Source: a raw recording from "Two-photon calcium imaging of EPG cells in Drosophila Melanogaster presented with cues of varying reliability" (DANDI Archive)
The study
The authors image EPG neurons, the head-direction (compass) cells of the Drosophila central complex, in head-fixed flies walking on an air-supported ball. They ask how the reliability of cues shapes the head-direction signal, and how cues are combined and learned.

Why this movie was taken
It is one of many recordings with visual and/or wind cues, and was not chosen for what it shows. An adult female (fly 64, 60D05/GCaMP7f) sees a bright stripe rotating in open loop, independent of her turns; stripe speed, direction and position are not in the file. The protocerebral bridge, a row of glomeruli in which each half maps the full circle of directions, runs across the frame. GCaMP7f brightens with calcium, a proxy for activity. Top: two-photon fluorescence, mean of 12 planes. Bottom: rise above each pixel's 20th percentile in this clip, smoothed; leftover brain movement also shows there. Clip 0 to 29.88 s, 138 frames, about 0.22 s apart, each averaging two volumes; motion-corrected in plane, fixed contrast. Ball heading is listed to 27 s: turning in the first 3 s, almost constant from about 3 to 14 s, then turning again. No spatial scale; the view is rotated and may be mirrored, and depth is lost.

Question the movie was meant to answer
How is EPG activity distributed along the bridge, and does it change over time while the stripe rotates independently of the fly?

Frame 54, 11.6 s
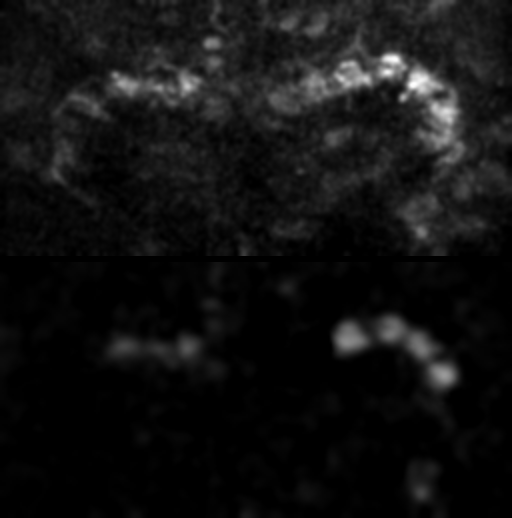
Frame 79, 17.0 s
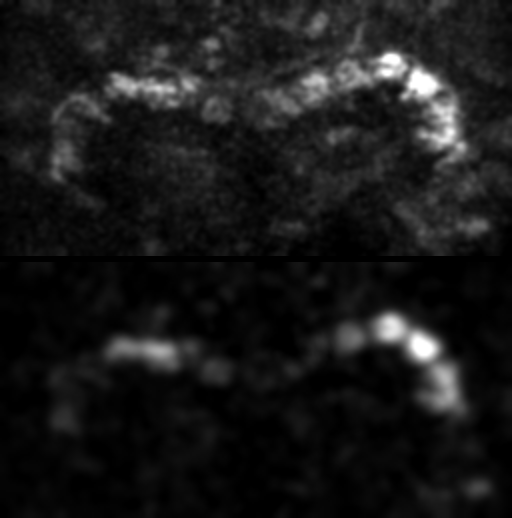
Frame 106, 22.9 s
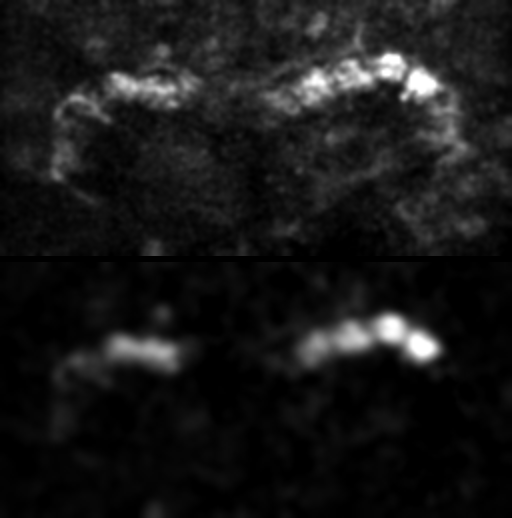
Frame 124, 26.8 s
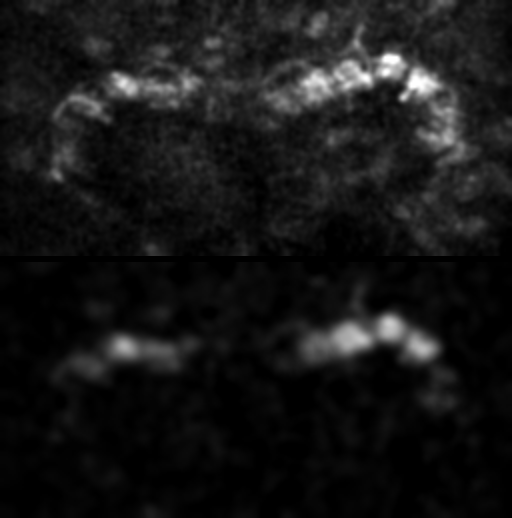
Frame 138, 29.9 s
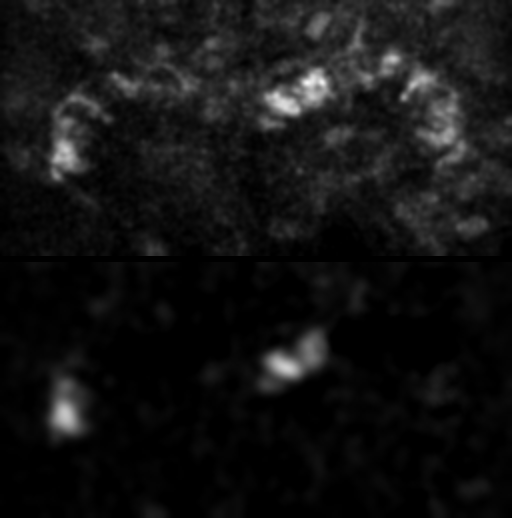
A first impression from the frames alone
EPG activity may rock back and forth over part of the compass while keeping the beat, so it is entrained without completing laps. Seen: activity alternates between the bend group and the inner pair (20.3, 21.2, 22.0, 22.9, 23.8, 24.6, 25.5, 26.4, 27.3 s), with the outer arm weak or dark. The fainter half alternates between outer end and mid-arm with little near-midline activity. In the kymograph, the inner glomerulus still switches on about every 1.9 s. Inference: the net rotation per cycle may have dropped from one to zero while the frequency stayed fixed, like an oscillator pushed through too weakly to wrap. The notes treat these as separate jumps; as a repeated state it would be a different dynamical regime of the ring. Weak fast wrapping remains possible, since a faint outer-arm signal is seen at 20.3 and 26.8 s, and at 22.9 s the bend's far side leads, which favours a jump over smooth backward motion.

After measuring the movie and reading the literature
Fly compass keeps beat without full turns
While a bright bar circled a fly, its brain compass pulsed steadily, but for some seconds its overall reading swung to and fro instead of going round, because one part of the ring was nearly silent; whether the activity itself ever moved backwards could not be settled.

Limits first: stripe position is not in the file, and two measurements leave it open whether activity ever moves backwards. Seen is the winding and the weak sector; the cause is untested.

Fly compass neurons form a ring, laid out twice along the protocerebral bridge. A circling stripe should carry one bump of activity round the ring per lap. The first reader saw activity alternate between two places late in this clip and proposed rocking on the beat without completing laps.

That observation holds. In 3 of 3 whole beats of the window, the decoded direction makes no net turn in either half, while the beat stays near 1.9 s. Nearby beats, at 15.8 and 17.8 s and again at 27.5 s, make full turns. The contrast survives 36 analysis variants. An earlier zero-winding spell, with the opposite side favoured, depends on scaling. The outer right glomeruli fall to about a seventh of their mean or less but keep a weak beat.

Whether the activity itself rocks is harder. On every return, in 4 of 4 beats and both halves, the far side of the bend lights first; synthetic slow rocking gives the reverse order. So slow back-and-forth motion is unlikely. But a synthetic return of 0.39 s also gives the forward sign, and the right half's lags are short. Glomerulus 3 fires twice per beat more strongly than before, as in rocking, and the inner pair goes dark in forward order in only 3 of 6 half-beats. I had treated an amplitude swap as decisive; controls show that fast backward returns pass it too.

The preferred account, at about even odds, is a forward sweep plus a standing component opposite the weak sector. Clipping alone does not abolish winding in simulation, so the standing part is needed. It could be a held bump, uneven visual weights or local inhibition; none was tested.

The projection matters. The mean of 12 planes and 0.22-s averaging, with calcium decay, cannot separate a jump from a fast return, and a population vector merges two simultaneous bumps. They are unlikely to create the missing outer-arm activity, because the same sampling shows that arm at 16-19 s. A 30-s excerpt cannot show how often the state recurs.

Fly 62 shows a similar sustained state, fly 66 only scattered beats, and fly 64's slower-beat clip 1 of 7. The claim covers two flies. I found no description in the source text read; its Extended Data Fig. 7 could not be seen. The nearest work opened, a ring-attractor model, predicts switching between competing signals at high cue speed.

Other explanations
Fast backward return or jump between two groups: about 0.35. Points (a) to (d) above favour it or fail to exclude it. Even in winding beats R4-R6 fire within 31 deg and R4 to R3 skips about 130 deg, so the motion is always uneven.
Slow, smooth back-and-forth (return 0.68 s or longer): about 0.05; wrong sign of return order in 8 of 8 half-beats, although harmonic and phase-spread measures resemble it.
Weak full wrap: the residual R7/R8 beat allows it; it is the limiting form of the preferred account.
Standing part is integrated heading: unsettled. From 20.6 to 26.4 s windowed ball heading moved about -57 deg and the standing direction about -19 (R) and -17 deg (L); visual drag could reduce the match.
Fixed gap in display or imaging (one panel missing): against, the standing direction differs by nearly half a turn between 3-13 s and 20.6-26.4 s, though the earlier epoch depends on scaling; R7 and R8 recover at 28 s.
Analysis artefact: rejected for 20.8-26.6 s by 36 variants, not for 3-14 s.

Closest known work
Nearest opened: PMC11365315, a ring-attractor model in which, with a competing shifting signal, a fast cue is not followed and the bump oscillates or switches between signals. Same: failed tracking under competition. Differs: simulation, peak position only. Left as new: recorded beats with zero net winding at an unchanged period, with one ring sector nearly silent.
PMC12321575 (opened): source; the bump follows some cue shifts and not others; no zero-winding state found.
PMC5440168 (opened): says cue jumps can reset the E-PG bump, citing Seelig and Jayaraman 2015 (PMC4704792, not available) and Kim 2017 (not opened).
PMC3866453 (opened): rodent cue-conflict model; no entrained zero-winding in passages read.
PMC10060160: abstract only, drift and reorientation of head-direction cells.

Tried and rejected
Timing swap as proof of a forward sweep: withdrawn, because synthetic fast backward returns (0.39 s and 0.19 s) pass it too; it excludes only symmetric rocking and a 0.68-s return. Clipping alone as the cause: rejected, synthetic winding stays -1. In the data, mean shift alone or beat-amplitude change alone also leaves -1, and multiplicative gain alone fails for the right half at 3-14 s. Synthetic waveform correlations in a check were not phase-aligned and are not used; aligned ones are in a check (0.67-0.99 for a 0.39-s return). A check stopped on a coding error and was redone in a check. Deconvolution (0.4 s) keeps zero winding at 21.8-27.7 s but makes one half flip at 8.3 and 27.7 s, where the vector is small, and turns R at 19.9 s to -0.97. The phase order in fly 62 is noisy; in fly 64's other clip the single zero beat keeps the winding-beat order except that glomeruli 2 and 3 swap. L6-L8 are dim and L8 borders R1; fly 62 has a bright cell near its left midline.

